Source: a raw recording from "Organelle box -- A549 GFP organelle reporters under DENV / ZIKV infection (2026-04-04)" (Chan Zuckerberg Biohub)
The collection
Live A549 human lung adenocarcinoma cells, each well carrying one GFP-tagged organelle marker, are imaged every 6 h uninfected or after adding Dengue or Zika virus, to follow organelles during infection. The GOLGA2 line has two wells per condition.

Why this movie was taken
It is one uninfected control field, from well B1, not chosen for what it shows. Left panel: GFP-tagged GOLGA2, marking the Golgi apparatus, as the archive's maximum projection, which may not span the cells' whole depth. Right panel: label-free phase of the same field, one plane, reconstructed from brightfield. Spinning-disk confocal, 0.352 µm per pixel. Only 3 frames, at 0, 6 and 12 h after the first; later frames had no cells in focus and were cut. In infected wells, filming began a few hours after virus was added; the dose is not given. Cells can move, divide or detach unseen between frames. GFP is shown at fixed contrast with gamma 0.7, and the brightest parts can saturate. Bleaching, drift and focus are not corrected. The predicted nucleus and membrane channels are not shown.

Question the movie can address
Without virus, what do the Golgi marker's shape, position and brightness, and the cells' number and form, look like over 12 h, as a baseline for the infected wells?

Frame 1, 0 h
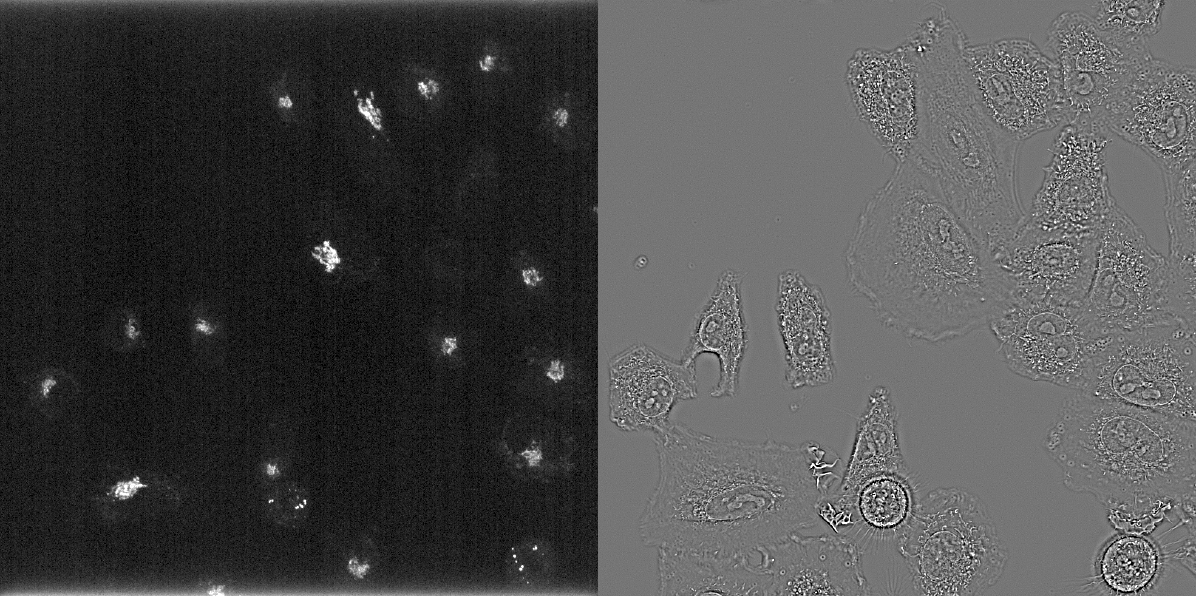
These A549 cells carry GFP-tagged GOLGA2 (GM130), a cis-Golgi matrix protein that helps tether vesicles arriving from the ER and link stacks into a ribbon. In interphase, dynein normally gathers that ribbon along microtubules near the centrosome, beside the nucleus. Dengue and Zika viruses assemble at the ER and mature through the Golgi, where furin cleaves prM; in BHK-21, Vero and mosquito cells they expand GM130-labelled Golgi [PMC8648732]. This uninfected field shows how much the Golgi varies without virus.

Most cells are attached and in interphase, with flat bodies, visible nuclei and nucleoli, and one compact, juxtanuclear GOLGA2 cluster resolved into knotted strands. The two broadest, thinly spread cells and an elongated neighbour with a drawn-out ribbon carry at least three times the GOLGA2 signal of a typical cell, probably reflecting cell size or higher expression. A few cells show only faint haze, from low expression or a Golgi outside the projection.

Two rounded cells in the lower part of the field, both with smooth outlines and radiating retraction fibres, have several scattered GOLGA2 puncta each instead of a cluster. That fits mitosis, when CDK1 phosphorylation of GM130 is known to promote Golgi disassembly by favouring importin-α binding over the tether p115 [PMC6754406], although chromosomes are not resolved and early death is not excluded. Dispersed Golgi is therefore not, alone, evidence of infection.

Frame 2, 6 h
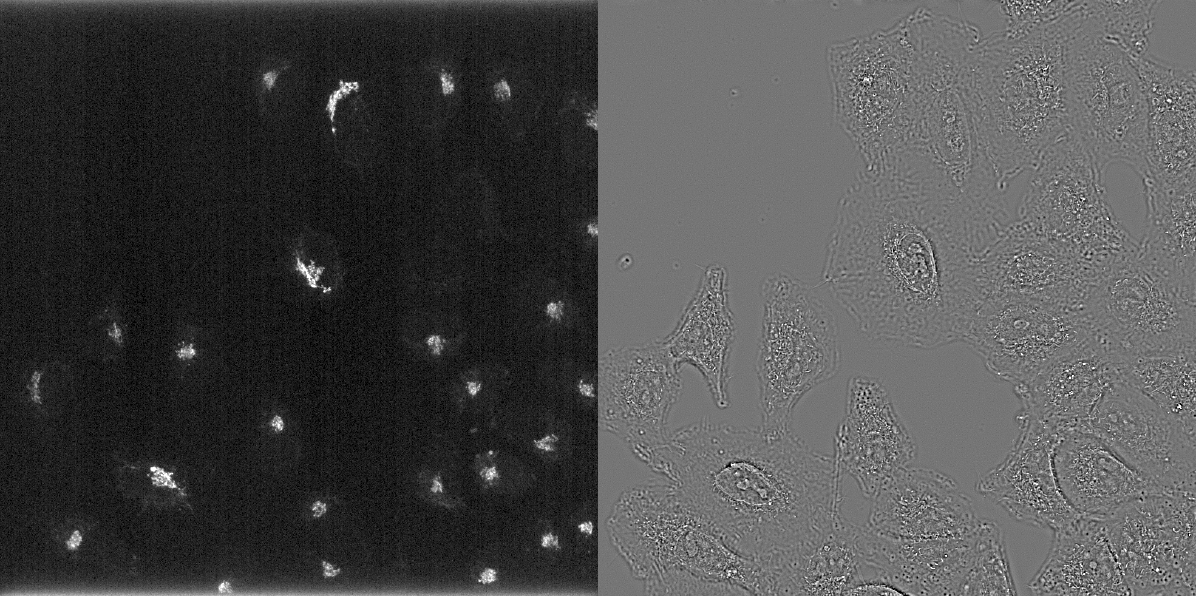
The two rounded cells have gone from their places, and no cell in the field now shows Golgi reduced to scattered puncta. Flat cells with compact, juxtanuclear GOLGA2 clusters occupy those areas. This fits mitotic exit, when GM130 dephosphorylation by PP2A is known to accompany Golgi reassembly [PMC8581157] and daughters respread. Division, migration or detachment went unseen, so no daughter pair can be assigned. Compact clusters have risen from about 17, not counting the two rounded cells, to about 26, with most of the gain in the lower right where those cells lay. If both divided they would supply four of the new clusters; other divisions and entry at the edges could supply the rest, a field shift of only about 6 µm adding little. Cells also spread into the gap, shrinking the cell-free area from over a third of the field to about a quarter.

In the interphase cells, the Golgi changed shape without dispersing. The upper elongated cell's ribbon now curves around one end of its nucleus, and the broad central cell's knot, about 12 µm long before, has opened into a strip of 16–20 µm along its nucleus, probably as microtubules and the nucleus repositioned during spreading and migration. The same three large Golgi remain by far the brightest, but they differ too little and saturate too much to rank among themselves. Ribbon elongation within 6 h is therefore part of the uninfected baseline.

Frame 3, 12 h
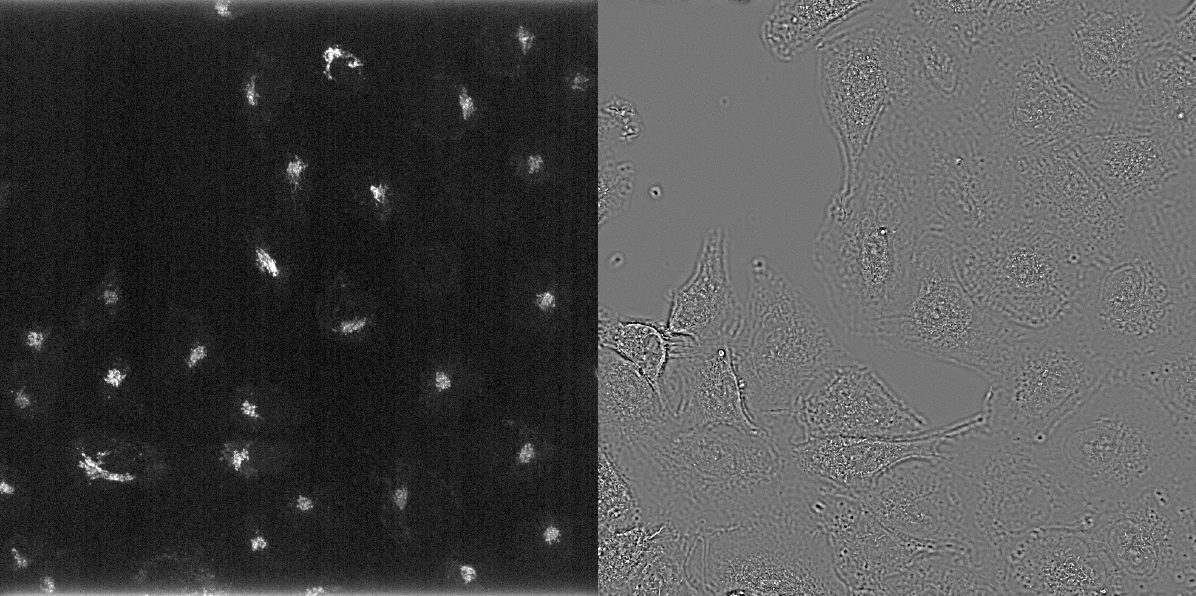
The interphase Golgi keeps remodelling while mostly staying beside the nucleus. In the large lower-left cell, the GOLGA2 knot that lay along one edge of the nucleus is now a crescent about 23 µm long hugging the other side, so ribbon and nucleus have shifted relative to each other. The upper cell's ribbon has bent into an uneven arch capping one end of its nucleus. A shorter, denser bundle of about 13 µm, near the former central cell, may be that cell's Golgi after a 16 µm move. Two more compact Golgi of nearly equal brightness, about 30 µm apart, have appeared close by, away from the frame edges. An unseen division or inward migration could explain them, so the central cell's identity, and hence true shortening of its ribbon, stays uncertain. Movement of microtubules, centrosome and nucleus during migration and respreading is the probable cause of the reshaping.

Distinct clusters number about 31, up from 26, and cells have filled more of the gap, leaving roughly 15% of the field bare, one reaching across with a long process. Migration and division could both contribute. Refractile, overlapping cells at the left edge could be crowding or contracting, yet their nearby Golgi remain compact. No rounded cell with mitotic-like puncta appears, but one flat cell, cut by the lower edge, has only faint GOLGA2 speckles spread around its nucleus, from low expression or a loose Golgi. The 12 h baseline is thus an increasingly crowded, mobile population with mainly compact, juxtanuclear Golgi and occasional diffuse exceptions.

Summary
GOLGA2 (GM130) helps maintain the cis-Golgi by tethering incoming vesicles and linking stacks. In interphase, dynein usually gathers the Golgi near the centrosome, which explains the single juxtanuclear cluster in most of these uninfected cells. At 0 h, two rounded cells with retraction fibres instead held scattered puncta, consistent with mitotic Golgi disassembly, although chromosomes were not resolved. By 6 h, flat cells with compact Golgi occupied those areas; re-formation after mitosis is plausible, but division itself went unseen. Meanwhile, the upper elongated cell's ribbon curved around its nucleus, and the broad central cell's knot opened into a strip. By 12 h, the lower-left cell's Golgi formed a crescent about 23 µm long on the other side of its nucleus. The central cell could no longer be followed with confidence, because two further compact Golgi had appeared near a dense bundle that may be its own. Compact clusters rose from about 17 (plus the two rounded cells) to 26 to 31 as cells filled much of the gap, through some mix of division, migration and a small field shift. Golgi organisation therefore persisted in most cells while its shape changed, probably following movements of the nucleus, centrosome and microtubules.

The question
The movie answers partly. All three frames show mainly flat, attached cells whose Golgi stay beside the nucleus, as compact knots, strips or arcs. Bright scattered puncta are clear only in the two rounded cells at 0 h; at 12 h one flat cell at the lower edge has faint, spread-out speckles. Brightness varies widely between cells, with three large Golgi at least about three times brighter than typical ones at 0 and 6 h; small changes over time cannot be separated from saturation, bleaching, focus or projection depth. Cell number rises and bare area falls from over a third of the field to about 15%, but growth cannot be separated from entry at the edges. At 12 h, refractile, overlapping cells at the left edge add variation in form. One field with six-hour gaps cannot give the range between wells or predict virus effects.

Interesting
1. Two broad cells and one elongated cell carry the largest, brightest Golgi, and their ribbons stretch into strips and arcs while smaller cells' Golgi mostly stay compact. Golgi size may scale with cell size or ploidy, or these cells may express more reporter. Breadth alone does not predict this: in another uninfected field of the same well, a very broad, flat cell shows only faint GOLGA2 speckles around its nucleus at 0, 6 and 12 h. DNA content and endogenous GM130 staining, measured against cell area, would test this.

2. Some flat cells, notably in the crowded right-hand region, show little or no GOLGA2 signal. Reporter silencing or a Golgi outside the projection could explain them; confidence is moderate. Full-depth stacks with a second Golgi marker would separate these, and matter before calling signal loss or faint dispersal an infection effect.

3. The rounded cells at 0 h contain several discrete bright puncta rather than uniform haze. They could be mitotic Golgi clusters that seed reassembly. The other field of this well strengthens mitosis: a rounded cell at 6 h holds similar puncta, and at 12 h a joined, rounded pair resembling a cell in cytokinesis has puncta in both halves. Confidence is fairly high for mitosis and low for seeding. Imaging every few minutes with DNA and caspase reporters would test both.

